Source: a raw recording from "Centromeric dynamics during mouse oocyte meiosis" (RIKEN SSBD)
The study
A collection of raw confocal time-lapses of mouse oocytes in meiosis, on SUMO, PIAS ligases, Sgo2 and PP2A at centromeres, and on centromeric cohesion.

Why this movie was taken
It is one of several recordings of oocytes expressing mEGFP-Rec8f(nc)-mCherry-CENP-C, a fusion whose Rec8 fragment is, by its name, non-cleavable; companion recordings use the cleavable form. The design suggests a cleavage reporter at kinetochores: cutting the linker would separate mEGFP from mCherry-CENP-C. That reading is inferred from the names. Left panel: fluorescence, maximum projection of 5 planes 3.9 µm apart; green mEGFP, magenta mCherry, probably both on the fusion (the archive's colour key seems copied from another set). Right panel: transmitted light, middle plane only. Field 35 µm, 0.138 µm per pixel; 193 frames about 2 min apart, 0 to 383.1 min. The stage at the start is not recorded. Whole-field jumps are probably re-centring. Images are smoothed, with fixed contrast per channel; a weak channel may be mostly background. Bleaching is uncorrected; one missing frame is black. Widely spaced planes can miss kinetochores.

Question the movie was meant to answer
How do the green and magenta signals at kinetochores behave over time in an oocyte carrying this fusion?

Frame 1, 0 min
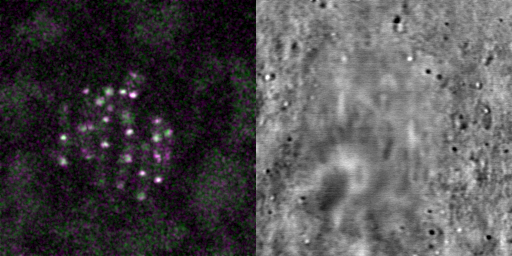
Meiosis I in a mouse oocyte has to separate homologous chromosomes while sister chromatids stay paired. The 20 bivalents are held together by cohesin containing Rec8. Each homologue's two sister kinetochores normally act as one unit, so about 40 kinetochore units attach to the spindle. In other work, once the anaphase-promoting complex has destroyed securin and cyclin B1, separase cuts Rec8 along the arms. Sgo2-PP2A protects pericentromeric Rec8 until meiosis II, but Rec8 at the centromere core is cut by the end of meiosis I, which lets sister kinetochores split [PMC8629431]. The fusion apparently places a Rec8 fragment that separase cannot cut between mEGFP and kinetochore-bound mCherry-CENP-C. If so, mEGFP should stay with mCherry through anaphase, serving as a control for bleaching or other loss in the cleavable version.

The kinetochores now carry both tags: most clear foci combine mEGFP and mCherry, consistent with an intact fusion, though their balance varies in this noisy signal. Some 28 to 33 foci scatter across roughly 15 µm, fewer than 40 probably because of overlap and the widely spaced planes. They form no tight plate or separated sets, and transmitted light shows a smoother zone that largely excludes cytoplasmic granules, without an obvious nuclear envelope. The oocyte is probably in prometaphase I, with bivalents still being arranged by a forming spindle, although a tilted metaphase spindle remains possible.

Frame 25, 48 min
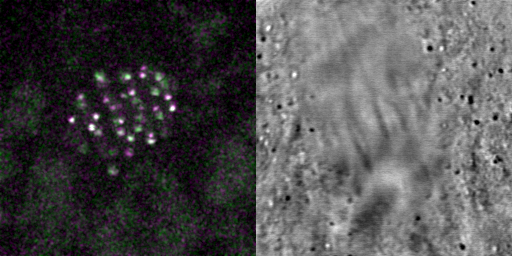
The bivalents are still being arranged, but their kinetochores now occupy a shorter stretch along the apparent spindle axis: about 12 µm for the main group, down from nearly 17 µm, while its width stays near 14 µm. Most of this gathering shows by 32 to 40 min, when foci form a rounded cluster. Kinetochore microtubules and chromosome-arm motors probably drive this congression, although a tilting spindle could also shorten the projected array. One kinetochore focus lies apart from the group at 48 min, so alignment is incomplete.

Transmitted light now shows longer, more parallel streaks through the granule-poor zone, probably microtubule bundles of an elongating spindle, though a better-matched focal plane could also reveal them. This favours late prometaphase I; no two separating sets have appeared.

The kinetochores keep both mEGFP and mCherry without a consistent shift in balance, so the fusion appears intact. Before anaphase this does not yet test resistance to separase.

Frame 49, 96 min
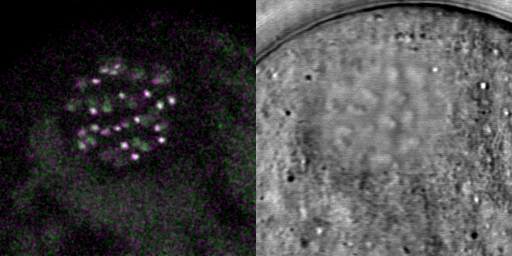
The bivalents gather into a metaphase-like plate, after which the spindle probably turns toward an end-on view. Between 64 and 80 min the kinetochores form an oblique band about 15 µm long and 8 to 9 µm thick. Short parallel streaks within it are probably bivalents stretched along the spindle axis, as expected when homologous kinetochores are pulled toward opposite poles while arm cohesin holds them together. Some of the streaks I earlier called microtubule bundles may also have been bivalents.

By 88 min the kinetochores spread across a disc about 14 µm wide, the bivalents appear as compact spots, and the granule-poor zone has become rounder. All three together fit rotation of the spindle, or of the whole oocyte, better than loss of alignment. Kinetochores also lie closer to the visible cortex, possibly through spindle migration, though the rotation confounds this.

Most kinetochores retain both tags, so there is no sign of cleavage. Anaphase is not evident, but end-on separation could be hidden in this projection.

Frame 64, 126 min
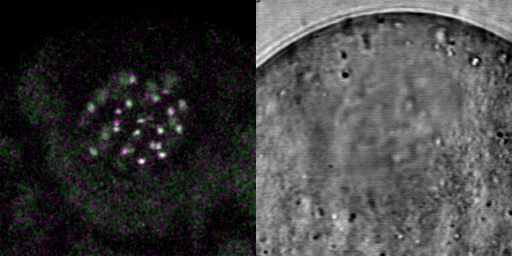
The bivalents probably remain in metaphase I, held together by arm cohesin while the spindle pulls on their kinetochores. The kinetochores stay in one group about 14 µm across, with no lasting split into two sets. In other mouse oocytes this stage can last hours, while the spindle checkpoint restrains the anaphase-promoting complex until attachments stabilise.

The array is reoriented rather than dispersed: kinetochore rows that ran nearly across the group at 96 min run obliquely by 106 to 116 min, then give way to a more irregular disc at 126 min. The spindle probably keeps turning or tilting, so my end-on reading should be softened to a changing, tilted view. The bivalents also lose contrast in transmitted light, probably because they tilt or leave the single focal plane.

Kinetochores retain mEGFP with mCherry; their balance fluctuates but shows no sustained loss of either. This fits an intact fusion, still untested by anaphase separase activity.

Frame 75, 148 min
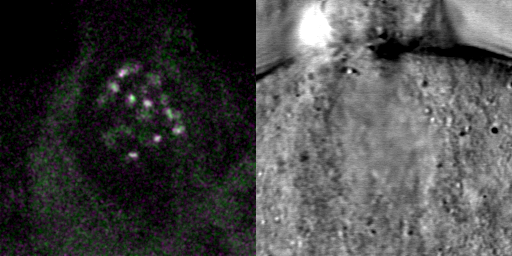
The oocyte has entered anaphase I and is beginning to extrude its first polar body. Until 140 min the kinetochores form one group about 13 µm long, and from 136 min they line up in rows running toward the cortex, probably along the projected spindle axis. By 144 min they span about 19 µm, with a larger group near the cortex and a smaller one deeper. Separase has probably cut arm cohesin, letting the spindle pull homologues apart. At 146 min only two faint foci remain deeper, and by 148 min the count has fallen from about 30 to about 20, as expected if one set has left the sampled planes.

By 148 min granular cytoplasm bulges through the cortex. In other mouse oocytes, actin polymerisation at anaphase pushes the spindle outward and makes the membrane protrude around it [PMC6168559]. The visible kinetochores are the cortex-side group, so they are probably the set heading into the polar body.

Kinetochores keep mEGFP with mCherry throughout. In two companion oocytes with the cleavable form, the mEGFP to mCherry ratio drops by roughly 40% within about 4 min of homologue separation; here it does not fall by 148 min. This supports an uncleaved fusion.

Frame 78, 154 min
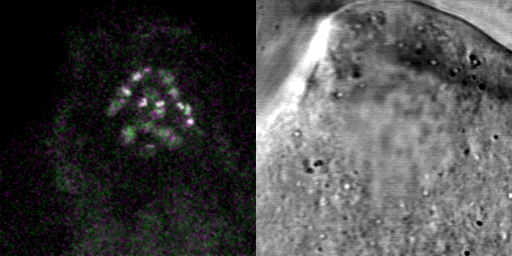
The oocyte is pushing its cortex out over one set of segregating homologues. The visible kinetochores hold a group about 10 to 12 µm across, with the same open, horseshoe-like layout from 148 to 154 min. About 20 foci show, against about 30 before 144 min, so this is probably the cortex-side homologue set; its partner is out of view, probably because the spindle is tilted out of the sampled planes. The distance between the sets therefore cannot be followed here.

The cortex bulges over the spindle's granule-poor zone: a narrow-necked protrusion at 148 and 152 min gives way to a broad, smooth dome by 154 min. An anaphase spindle pushed against the cortex could produce the bulge, as in other mouse oocytes [PMC6168559], but so sudden a change in outline may partly reflect a different focal plane. Polar body cytokinesis is not shown.

Most kinetochores still carry mEGFP with mCherry, and their balance shows no fall through the first ten minutes of anaphase, when the cleavable form in companion oocytes loses roughly half its mEGFP signal relative to mCherry. The fusion looks uncleaved.

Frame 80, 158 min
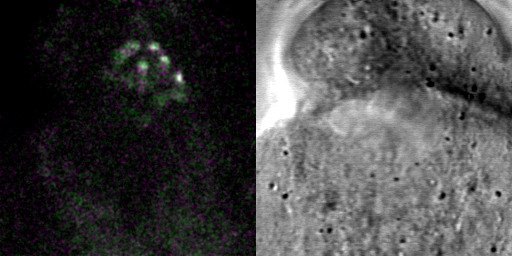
The oocyte is probably forming its first polar body. The protrusion over the spindle rounds up, and by 158 min a cleft cuts in beneath one shoulder while a dark band, perhaps the matching furrow or a fold, marks the opposite side. In other oocytes, a RhoA-driven actomyosin ring guided by the anaphase spindle makes such a constriction. The neck remains open, so cytokinesis is not complete. A neck was also visible at 148 and 152 min, so the smooth dome at 154 min was more likely a different section through this bulge than a new stage.

The kinetochores keep their horseshoe layout until 156 min. By 158 min the deeper foci have faded, leaving an arc about 10 µm across just inside the protrusion's base, as expected for a homologue set being carried out with the spindle. Focus drift or plane sampling probably explains so abrupt a loss of the deeper foci, and the egg's set stays out of view.

The remaining foci look richer in mEGFP than mCherry, the opposite of what cleavage should produce, though one dim frame shows no trend.

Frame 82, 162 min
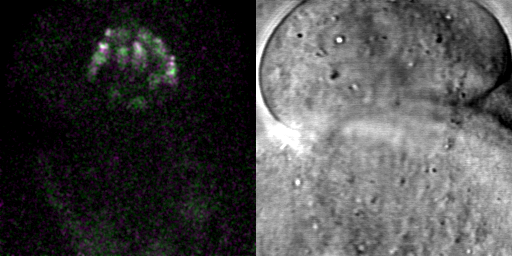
The oocyte continues to shape its first polar body, and the visible kinetochores now sit inside it. By 162 min clefts flank both sides, so the dark band at 158 min was probably part of a real furrow. The cytoplasmic neck remains more than 20 µm wide, so cytokinesis is incomplete. The protrusion is about 34 µm across in this section; polar bodies in two companion oocytes also span roughly 30 µm, so this width is not peculiar to this cell, though its three-dimensional shape is unknown.

The kinetochores dim at 160 min, then reappear by 162 min as a 12 µm arch with deeper foci and short streaks pointing toward the neck. Such rapid recovery favours focus or plane sampling as the cause of the 158 min loss. The group can be followed from the cortex-side half of the 144 min split into the protrusion, so it is probably the polar body's homologue set, with the egg's set below the sampled field or planes.

Kinetochores again show clear mCherry with mEGFP, so the 158 min imbalance did not last and the fusion still appears intact.

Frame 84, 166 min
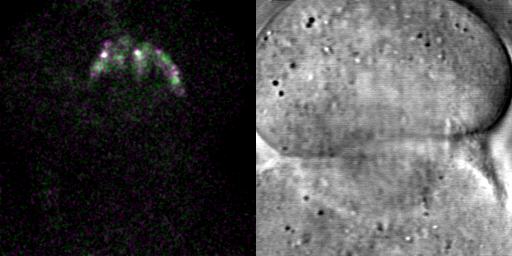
The oocyte is probably tightening its cytokinetic furrow between itself and the polar body. Clefts reach inward from both sides, narrowing the visible neck from about 24 µm at 162 min to 20 µm and then roughly 15 µm, and by 166 min a faint line joins them across the base. A contracting actomyosin ring could do this, but a changing section through the neck could produce part of it, so complete separation is not shown.

The kinetochores stay inside the protrusion, in an arch about 13 µm wide that bows toward its outer cortex, with some streaks trailing toward the neck. The deeper foci are gone by 164 min and have not returned. With the furrow below, this layout fits a segregated polar-body set drawn to its spindle pole, although the egg-side partner is still out of view.

The arch keeps both mEGFP and mCherry. Some outer foci look richer in mCherry, but the balance varies from focus to focus without a sustained loss of mEGFP, so cleavage is not evident.

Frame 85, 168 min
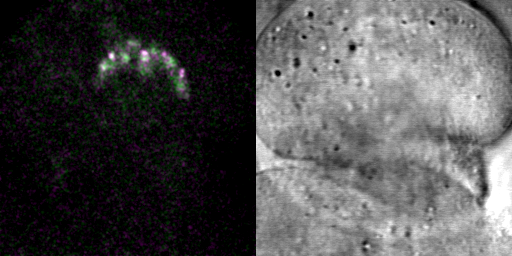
The oocyte and its polar-body-like protrusion are still reshaping their boundary, with no sign that cytokinesis has finished. The straight line across the base at 166 min has given way to an oblique seam on one side. On the other, a granular, pointed wedge of cytoplasm or membrane fold hangs over the egg's shoulder, with a bright cleft beneath it. A furrow contracting unevenly could fold the surface this way, but the protrusion's granules also change pattern, so a different section probably contributes. The faint line I described at 166 min is therefore weak evidence for a closing neck.

The kinetochores keep their arch, still about 13 µm wide and bowed toward the outer cortex, but the streak trailing toward the neck from its middle is shorter. This fits one set staying clustered, probably on a polar spindle end, although no egg-side partner appears.

The arch retains mEGFP alongside mCherry. A few foci look richer in mCherry, but mEGFP persists along the row, so cleavage is not evident.

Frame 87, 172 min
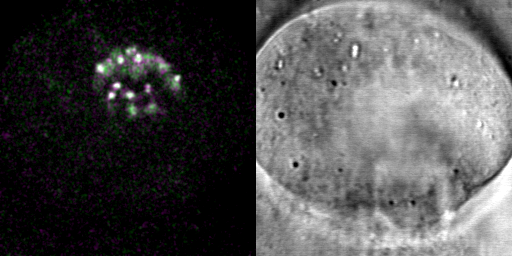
The polar body's kinetochore array is probably a ring or disc of chromosomes, of which the arch was only a part. The arch, about 12 µm wide, barely changes by 170 min. By 172 min six or seven deeper foci appear within its mouth, making an incomplete ring roughly 9 µm deep. They appear within one frame as the cytoplasmic granules also change, so a changed section or tilt explains them better than chromosome movement.

Both groups lie inside the protrusion, too close to count as homologues separated across a furrow. Together they make 16 to 19 foci, about half of the 30 or so seen before anaphase, so they fit one homologue set seen more completely rather than the two halves of unseparated bivalents.

The oocyte's protrusion now appears as a broad, rounded body, and the wedge at its base has become a shallow cleft. A darker granular zone about 10 µm wide at its base may be the neck, but cytokinesis is not resolved.

The reappearing kinetochores carry mEGFP with mCherry, so the fusion still looks intact.

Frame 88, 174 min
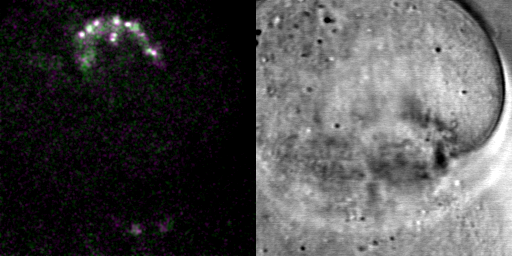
The oocyte has completed homologue separation in anaphase I, and the egg's set now begins to show. Two faint kinetochore foci lie in the egg, beyond the granular base of the protrusion and about 27 µm from the arch inside it. That spacing is far too large for a bivalent, but fits an elongated anaphase spindle. The field has shifted toward the egg by about 4 µm, so these foci would have been just outside it at 172 min; they probably mark the edge of a partner set that was already there. Two foci alone do not show how complete the segregation is.

The protrusion's kinetochores keep their arch, about 12 µm wide, while most deeper foci drop out again, as expected from changing section or tilt. Dark granules and a notch mark the probable furrow, but cytokinesis remains unresolved.

The arch retains mEGFP with mCherry, about 30 min after anaphase began, now stronger support for an uncleaved fusion. The egg-side foci are too dim to judge their balance.

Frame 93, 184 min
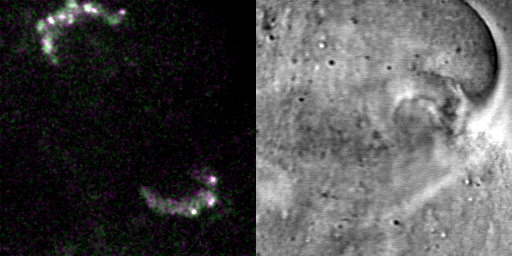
The oocyte has separated its homologues into two sets in anaphase I, and both are now visible. In the egg, two faint foci become a crescent of about ten kinetochore foci by 180 min, some 10 µm wide, mirroring the 12 µm arch inside the protrusion. Each bows away from the other, as expected when chromosomes gather at opposite spindle ends.

The projected distance between the sets grows slowly, from about 27 to 28 µm at 174 to 176 min to nearly 30 µm by 184 min, so fast separation is over. The line joining them swings gradually by about 20° from 176 min. The spindle or protrusion is probably rotating, which may account for part of this increase and help bring the egg's set into the sampled planes.

The furrow deepens at one shoulder, where a bright cleft undercuts the protrusion; a rounded body about 8 µm across nearby may be folded cortex or the neck. Cytokinesis is unresolved.

Both sets retain mEGFP with mCherry, strengthening the evidence that the fusion survived anaphase uncleaved. The egg's set looks slightly richer in mCherry in places, without clear mEGFP loss.

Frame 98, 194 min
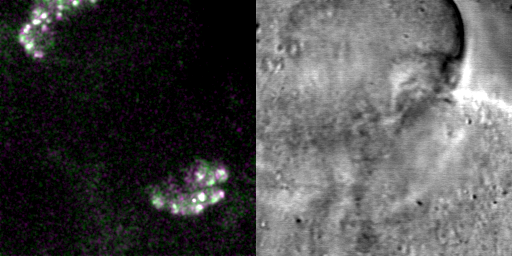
The egg is holding its homologue set together after anaphase I, and this set now looks like part of a ring. Its kinetochore crescent gains a second limb from 188 min, and by 194 min two nearly parallel rows, about 10 µm long, join at one end. The polar body set also shows foci inside its arch from 190 min. Both were probably chromosome rings around the spindle ends, now tilted or better sampled, although the egg's chromosomes may also be rearranging towards meiosis II. The projected distance between the sets edges up from about 30 µm to about 31 µm by 190 min and then levels off, so spindle elongation has nearly ended.

The oocyte is still remodelling its furrow: the rounded body at the neck loses its outline, and the cleft beside it becomes a compact fold. Focus changes may contribute, and abscission is not shown.

Both sets retain mEGFP with mCherry. The egg's foci now show clear mEGFP, so their slight mCherry excess at 184 min was not lasting cleavage, and the fusion still appears intact.

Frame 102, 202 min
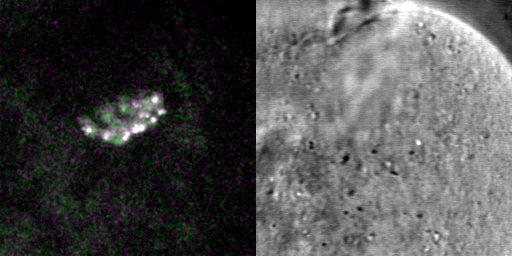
The egg and its polar body are probably nearing the end of cytokinesis. A thin boundary sharpens from the furrow notch and by 202 min can be followed for roughly 15 µm between the two cells. Plasma membranes meeting as the furrow closes could produce this line, but a better-matched focal plane could too, and abscission is not shown. Streaks in the granule-poor zone run from the boundary toward the egg's chromosomes, perhaps persisting spindle microtubules.

The egg's kinetochores stay about 13 µm from the notch, so their apparent travel follows the whole cell being moved in the field, which also takes the polar body set out of view. The two rows become a filled oval by 196 to 198 min, then a flatter group about 12 by 6 µm at 202 min. A tilting disc or ring explains this readily; compaction toward a meiosis II plate is also possible.

The egg's kinetochores still pair mEGFP with mCherry, so the fusion remains apparently uncleaved there.

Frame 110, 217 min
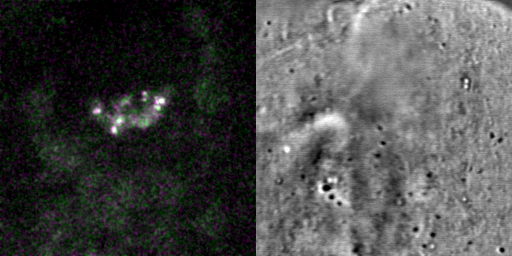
The egg's chromosomes are rearranging, or tilting, within a set that still stays together after anaphase I. Until 208 min their brightest kinetochores line the edge facing away from the furrow, where poleward pulling would have left them. From 210 min this row becomes irregular, and by 217 min fewer distinct foci form an open ring about 10 by 6 µm. In other oocytes, a meiosis II spindle now assembles and sister kinetochores start attaching to opposite poles; this could loosen the row, but tilt and missed planes could too. No meiosis II plate is evident.

The spindle zone stays granule-poor while its streaks fade into a smoother, rounder patch from 208 min. Anaphase microtubules may be disassembling, though the single plane may have shifted. A bright hooked ridge sharpens beside the chromosomes; its identity is unclear, but a similar hook lay near the spindle during the first hour. Abscission remains unshown.

Each remaining focus keeps roughly its earlier brightness while about 16 foci fall to about 13, so the weaker total more probably reflects overlap or foci leaving the planes than bleaching. The bright foci retain mEGFP with mCherry, so selective mEGFP loss is not evident.

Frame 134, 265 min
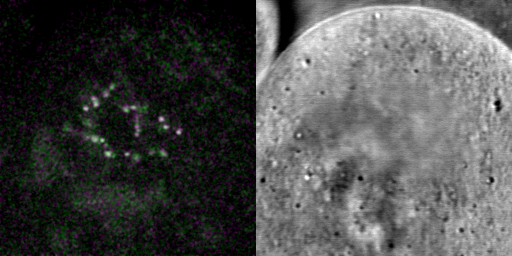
The egg's chromosomes are loosening from their anaphase I cluster, probably into prometaphase II. Their kinetochores form a compact band about 9 to 11 µm long until about 230 min, then draw out into a thin, nearly straight row about 14 µm long and 5 µm wide by 243 to 247 min. By 265 min they surround an open ring about 15 by 9 µm. Tilt cannot explain the lengthening, but the row opening into a ring could simply be one flat array turning from edge-on toward face-on. A meiosis II plate is not established.

The number of resolved foci rises from about 15 to about 24, while each focus falls to roughly half its brightness in both tags. Bleaching alone would not add foci. Unstacking of the crowded cluster contributes, and sister kinetochores may be coming apart, as happens after meiosis I in other oocytes [PMC8629431], though sisters cannot be assigned.

The kinetochores sit in a broad granule-poor zone, perhaps a forming spindle, although few microtubule streaks show. The egg's cortex is a smooth dome from 257 min, with a dark gap from a neighbouring body, perhaps the polar body; a shifted view contributes, and abscission remains unshown.

mEGFP persists with mCherry, so selective cleavage is not evident.

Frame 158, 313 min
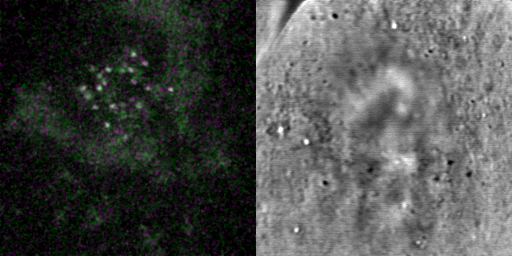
The egg's chromosomes are probably in prometaphase II, gathering on a spindle but not yet aligned. The open kinetochore ring starts to fill in by 281 min, then contracts from about 16 µm long to a rounded cluster of roughly 9 to 10 µm by 297 min, with one or two outliers. It loosens slightly to about 12 by 10 µm at 313 min, so the spread seen by 265 min was temporary. Growing microtubules may be drawing chromosomes inward while unstable attachments keep them shifting, but a tilted plate or ring could look similar. Each frame now resolves about 25 foci. If the egg kept 20 dyads, that exceeds one focus per dyad, so some sister kinetochores have probably split, although pairs cannot be assigned.

The kinetochore cluster overlies the hooked ridge noted earlier. A similar hook lay apart from the kinetochores in the first hour, and the cluster has since drifted across this one, so it is probably not chromosomes or spindle; an out-of-focus surface or refractile droplet is likelier. Diffuse fluorescence surrounds this zone, perhaps cytoplasmic autofluorescence or unbound fusion kept out by the spindle.

Kinetochores still carry mEGFP and mCherry. Several look richer in mCherry at 289 and 305 min, but mEGFP is clear at 313 min, so cleavage is not evident.

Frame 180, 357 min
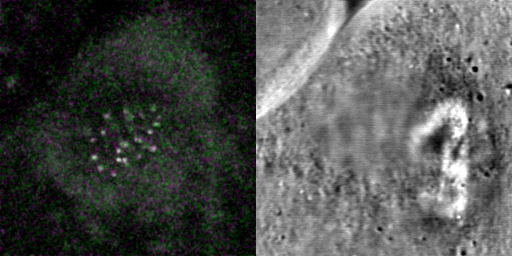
The egg's chromosomes are probably settling on a meiosis II spindle. Their kinetochores stay in one cluster throughout, passing through a looser oblique band at 343 min and measuring about 9 to 10 µm each way by 357 min. Balanced pulling on sister kinetochores could hold them there; in other mouse eggs, Emi2 then restrains the anaphase-promoting complex and maintains metaphase II arrest. A plate seen face-on or tilted would look like this, but prometaphase II remains possible.

The cluster lies in a granule-poor zone with faint bands, probably the spindle region, and diffuse fluorescence partly encircles it. The hooked ridge now sits in sharp relief beside the kinetochores, on the opposite side from where it lay at 217 min, which again separates it from the chromosomes; its identity stays unclear. A smooth boundary separates the egg from the neighbouring body, perhaps the polar body, though abscission is not shown.

Kinetochores retain both tags. Some look richer in mCherry at 335 and 349 min, but mEGFP persists at 357 min, so cleavage is not evident.

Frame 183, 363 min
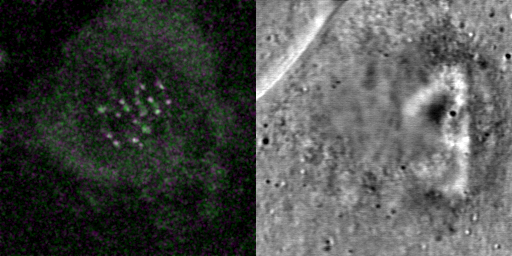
The egg's chromosomes are probably being held on the meiosis II spindle, with little net change over these six minutes. Their kinetochores remain one cluster about 9 to 10 µm across, in the same granule-poor zone. Individual foci come and go, and a small row sits slightly apart from the rest at 363 min, but this is no larger than the reshuffling between neighbouring frames and does not show sister separation. Oscillating attachments or a slowly tilting spindle could cause it, as could missed planes. The steady outline fits metaphase II arrest, though prometaphase II is still possible because no edge-on plate appears.

Kinetochores keep mEGFP alongside mCherry: mEGFP looks stronger at 359 min, and the balance is mixed again by 363 min. Some mEGFP-rich and mCherry-rich spots lie side by side, perhaps neighbouring kinetochores, noise or slight movement between channels. The fusion therefore still appears uncleaved, but without visible anaphase II this is not a second test of separase resistance.

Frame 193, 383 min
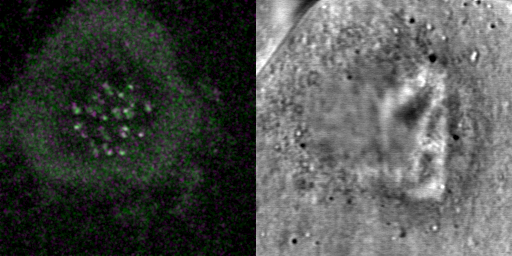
The egg probably holds its chromosomes on a meiosis II spindle through the last frame. Kinetochores stay in one broad disc, about 10.5 by 9.5 µm at 383 min, with roughly 25 evenly scattered foci. Its travel matches that of the whole cell, and no focus escapes or splits into an anaphase II set. A metaphase II plate seen face-on would look like this, with sister centromeres still joined under Emi2-dependent arrest, but persistent prometaphase II cannot be excluded.

Diffuse fluorescence now encircles a darker zone about 15 µm wide around the kinetochores more completely, probably organelle-rich cytoplasm excluded by the spindle, better sampled by tilt or focus. The hooked ridge gains an inner strand and narrow pockets by 377 to 383 min; a surface or droplet coming into focus could do this, and nothing shows that the cell itself is folding.

Kinetochores still carry mEGFP with mCherry, at a ratio no lower than before anaphase I. The fusion therefore appears to have survived anaphase I without selective mEGFP loss, as expected for a non-cleavable control; meiosis II separase was not tested.

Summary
Oocyte meiosis I pulls homologues apart when separase cuts arm cohesin, while protected pericentromeric cohesin keeps sisters paired. Here the kinetochores, scattered at 0 min, congress by about 40 min and form a metaphase-like band at 64 to 80 min, before the spindle apparently turns. Anaphase I begins at about 144 min. The cortex-side homologue set moves into a protrusion that bulges from 148 min and is flanked by furrows by 162 min. In other oocytes actin pushes the anaphase spindle outward to make this bulge [PMC6168559]. The egg's set is hidden until 174 min; the sets then lie 27 µm apart, reaching about 31 µm by 190 min. Abscission is never shown.

The egg's kinetochores stay clustered to about 230 min, draw out to a 14 µm row by 245 min, open to a ring by 265 min, then regather by 297 min. They hold a roughly 10 µm disc to 383 min, probably on a meiosis II spindle in metaphase or prometaphase. No anaphase II occurs.

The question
MEGFP and mCherry stay together. Their ratio at kinetochores, in display units, is about 0.95 before anaphase, 1.0 to 1.1 in both separated sets afterwards, and about 1.1 at the end. Another oocyte with the non-cleavable form also stays flat, at 0.9 to 1.05. In two oocytes with the cleavable form, the ratio falls from about 1.05 to 0.64 within about 4 min of homologue separation and to 0.3 to 0.5 within 20 min. Separase therefore reaches this kinetochore site in meiosis I, and Sgo2-PP2A does not fully shield it there. The mEGFP retained here is best explained by the non-cleavable Rec8 fragment. Display scaling limits the precision, a small loss could hide in the noise, and meiosis II separase was not tested.

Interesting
1. Kinetochores of the cleavable companions lose mEGFP almost as soon as homologues part. Endogenous centromere-core Rec8 is also cut in meiosis I, but by late telophase [PMC8629431], so the CENP-C site may be less protected. Confidence is high for the fast loss, low for the reason. Comparing the same reporter with and without Sgo2 would test it.

2. Resolved foci in the egg rise from about 15 at 200 to 240 min to about 25 from 270 min, while each loses about half its brightness in both tags. With 20 dyads expected, some sister kinetochores have probably split on entering meiosis II. Confidence is moderate, because crowding and bleaching contribute and the other non-cleavable oocyte dims without passing about 20 foci. Fine z-stacks with sister pairing would test it.

3. Kinetochores form arches or hollow rings on both sides after anaphase (172 to 217 min). Chromosomes may surround a central microtubule bundle or keep an earlier ring arrangement. Confidence is moderate, because tilt and missed planes distort shape. Fine z-stacks with labelled tubulin and DNA would show it.

